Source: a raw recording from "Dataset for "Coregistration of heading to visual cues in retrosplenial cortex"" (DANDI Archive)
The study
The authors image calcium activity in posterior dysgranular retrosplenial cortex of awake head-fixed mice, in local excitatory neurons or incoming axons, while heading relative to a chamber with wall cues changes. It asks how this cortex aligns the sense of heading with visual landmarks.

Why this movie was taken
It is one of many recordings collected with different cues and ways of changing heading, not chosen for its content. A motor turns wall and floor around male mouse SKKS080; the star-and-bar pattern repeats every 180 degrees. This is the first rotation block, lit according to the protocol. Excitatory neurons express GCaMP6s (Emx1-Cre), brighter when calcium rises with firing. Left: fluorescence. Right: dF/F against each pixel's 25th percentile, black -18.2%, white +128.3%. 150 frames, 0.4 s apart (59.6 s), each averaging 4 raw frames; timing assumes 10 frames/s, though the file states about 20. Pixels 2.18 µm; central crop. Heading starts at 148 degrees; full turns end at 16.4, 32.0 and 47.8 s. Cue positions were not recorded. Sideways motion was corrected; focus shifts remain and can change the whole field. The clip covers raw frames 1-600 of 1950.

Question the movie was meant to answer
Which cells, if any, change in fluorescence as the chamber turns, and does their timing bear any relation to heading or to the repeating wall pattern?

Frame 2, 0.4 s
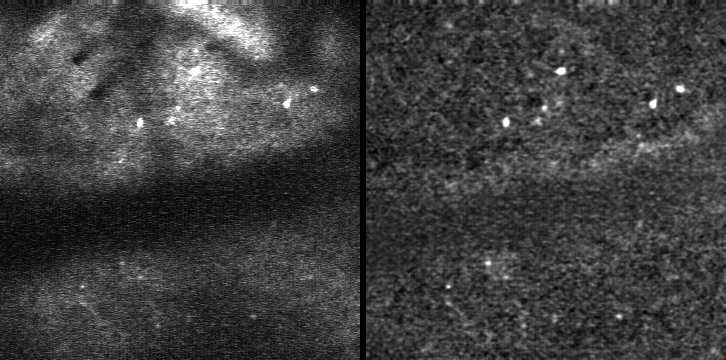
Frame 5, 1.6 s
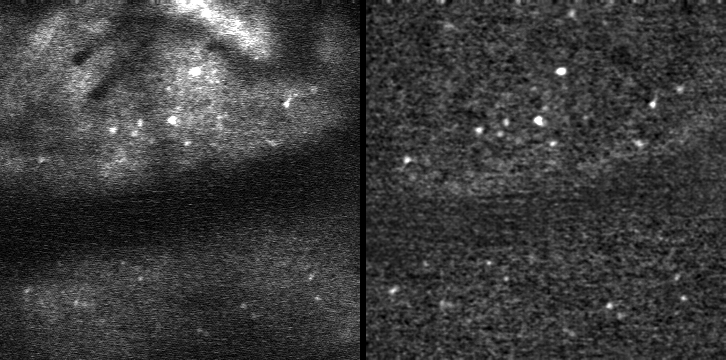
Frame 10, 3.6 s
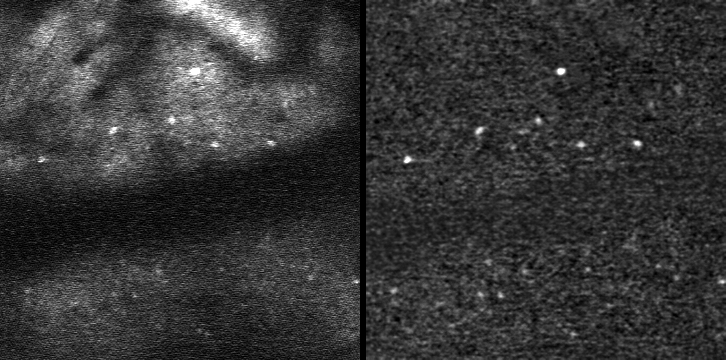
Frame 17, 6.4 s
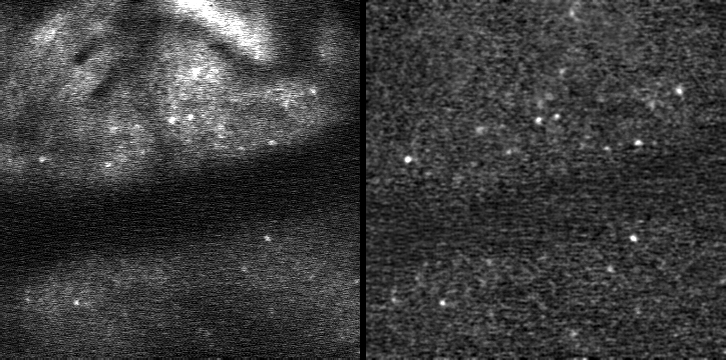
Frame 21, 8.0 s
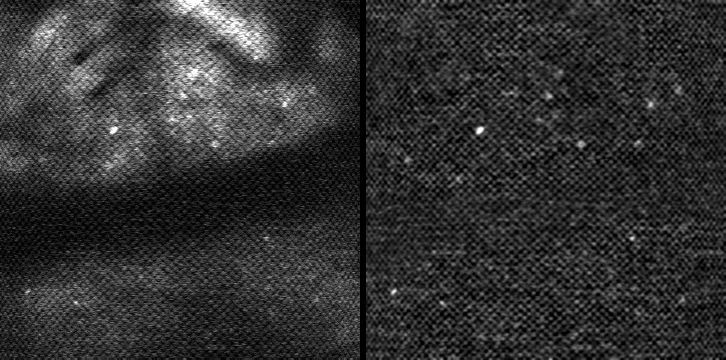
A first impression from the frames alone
A process and its vessel-side companion emerge just after each turn boundary on all four turns. Frames: the same short, elongated structure is visible at 0.4-1.6, 16.8, 32.8 and 48.8-49.2 s. Turns end at 16.4, 32.0 and 47.8 s, so it appears within about a second or so of the same heading each time. The right-hand vessel-side structure follows at nearly the same phase (about 2.4, weakly 17.6, 33.2, 49.2 s). Fine spots elsewhere emerge in several of these frames. The notes follow the vessel-side structure but do not link the process to all four turns. Counter-evidence: the process is also visible at 6.8-8.0 and 52.4-53.6 s. Inference: either a heading-linked response shared by neighbouring neurites, or a small once-per-turn focal displacement from the rotating chamber or the mouse's posture. Field brightness did not follow heading, but a small plane shift need not change mean brightness. The second explanation matters because a repeatable mechanical shift could mimic heading tuning and contribute to the weak same-heading agreement between recordings, which has no 180-degree peak.

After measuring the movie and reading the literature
One of two neighbours keeps its heading response
Two neighbouring structures in one mouse's retrosplenial cortex brightened near the same heading on each turn of the chamber, but in a second recording of the same field one did so on 3 of 4 passes and the other on none, which fits one possible heading-responsive cell better than a focus shift lifting both.

What could not be tested comes first. There was no z-stack, static marker, running speed or dark block here, and my tuning test found nothing in a seven-turn movie from another mouse. The causes below are inferred; the recurrence is seen.

The branched, soma-sized structure peaks at 155-172° on 4 of 4 turns (15.5, 14.5, 6.2, 8.4 noise SD), with the vessel-side cell about 0.4 s later on turns two to four. But the branched structure has comparable events at 303° and 259°, and turn one coincides with an image-settling transient that also lit it at the start of the second recording, at 238°. Three clean turns remain.

rec_16005614 is the same field (mean-image correlation 0.97). There the vessel-side cell responds on 3 of 4 heading passes (16.5, 5.1, 17.4 SD) and the branched structure on 0 of 4. In total the vessel cell answers 6 of 7 clean passes. For windows near the main movie's heading p=0.017-0.026 in the second recording, 0.052-0.060 for one earlier window, and p=0.026 after removal of field and population activity.

Several measurements weaken this. Five of its eleven peaks lie at other headings. Its turn-to-turn correlation within the second recording is nil (0.012, p=0.42). Another heading offset matches its two tuning curves better than the true one. Of 112 regions, 12 carried their best window across at p≤0.05 where about 6 were expected, so it is not exceptional in a search. I call it a possible heading cell, 55%.

The mechanical reading is unlikely but not excluded. A once-per-turn plane shift should lift both structures in both recordings. Cell-masked structural measures showed no significant change at this heading after settling; an injected 15% plane change was detected in both movies, a 0.7-pixel blur clearly only in the main one. The static dot beside the branched structure does not follow it (r=0.06). A smaller shift could escape.

For the branched structure I favour chance or brain state: the field was brighter in this window in the main movie only, correcting the reader, and the structure tracks it (r=0.68).

Could processing have made it? Averaging four frames and halving the pixels cannot create events with soma-like shape lasting several frames; stripe interference overlies some frames but not all event frames. Traces came from the fluorescence panel, so dF/F scaling is not involved. The excerpt matters: 600 of 1950 frames give few passes and include the onset.

The nearest paper opened, PMC10082791, reports unimodal heading cells under this pattern. Left as new is one pair in one mouse, one of which repeats.

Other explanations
1. Once-per-turn axial shift (about 8%). For: no z-stack; the paper's Methods passages give X-Y registration only; a contrast dip in main at 155-200° (-0.47 SD, p=0.15; with the onset included the 155-195° dip was -0.62, p=0.052, and template correlation -0.54, p=0.03). Against: no proxy is significant after 10 s in either movie, and the dip does not repeat (+0.33, p=0.16). Sensitivity: an injected 0.7 px blur was detected in main (p<0.01) but not clearly in the second (p=0.096); a 15% image shift toward the other recording's plane was detected in both (p=0.017, p<0.01). The static dot beside the process does not follow it (r=0.06) or the window (+0.05, p=0.90). Only one structure recurs in the second recording. Smaller shifts, or shifts without these signatures, are not excluded.
2. Arousal or running bouts falling in phase by chance (about 45% for the process). For: process correlates with field (0.68 over the clip, 0.49 after 10 s), the field is raised in the window in main only, and after regression the process has p=0.061. Not testable: no speed for these clips. The vessel cell survives regression in both (p<0.01; 0.026).
3. Visual response to the repeating pattern (about 10% for the vessel cell). Against: no consistent 180° response. Not excluded: asymmetric or non-visual chamber cues.
4. Chance for the vessel cell (about 30%). For: 5 of 11 peaks off-heading, the search result above, and 15 of 112 ROIs passing this window in the second recording (about 6 expected), so population activity was itself raised there.
5. Recording-onset transient: seen to affect turn 1; cannot explain later turns.
6. Parts of one neuron. Against: they diverge in the second recording.

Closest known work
Nearest: PMC10082791 (opened, passages), same data and same class of cell. Left as new: only the description of this pair and that one of the two repeats in a second block; no new principle.
PMC7318612 (opened, passages): axial shifts of several µm in awake mice change apparent synaptic activity and its correlation with running. Same concern as the mechanical reading; differs in being locomotion-linked, in V1, with vessels as z marker.
PMC7064342 (opened, passages): landmark-anchored retrosplenial neurons in head-fixed mice; virtual linear track, not rotation.
PMC10932540 (abstract in search only): retrosplenial and thalamic head direction by tetrodes.
PMC8823706 (abstract only): angular head velocity cells, not heading.

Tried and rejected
Mechanical proxies over the whole trace: the first two main-movie components are an interference/stripe pattern and unusable as z. First-harmonic tests gave p≈0 for main-movie contrast and the dot at (256,57) with the onset included; after 10 s, in the heading window, neither is significant (contrast p=0.15; dot -0.11, p=0.76). The static dot at (295,95) gave a first-harmonic p≈0 in the second recording but +0.40, p=0.17 in the window after 10 s. The injection script crashed once and was rerun.
Positive control for tuning, rec_16005650 (7 turns, another mouse): failed, 1% of 103 ROIs at p<0.05, so my tuning test was not shown to work on a known case. rec_16005610 is another field.
Joint turn-to-turn correlation over both recordings: vessel 0.142, p=0.01; process 0.03, p=0.31. Within the second recording alone the vessel cell's turn-to-turn correlation is 0.012, p=0.42, against the heading reading: it was active over 258-78° in the first 8 s. Third neighbour: main p<0.01, second p=0.21.

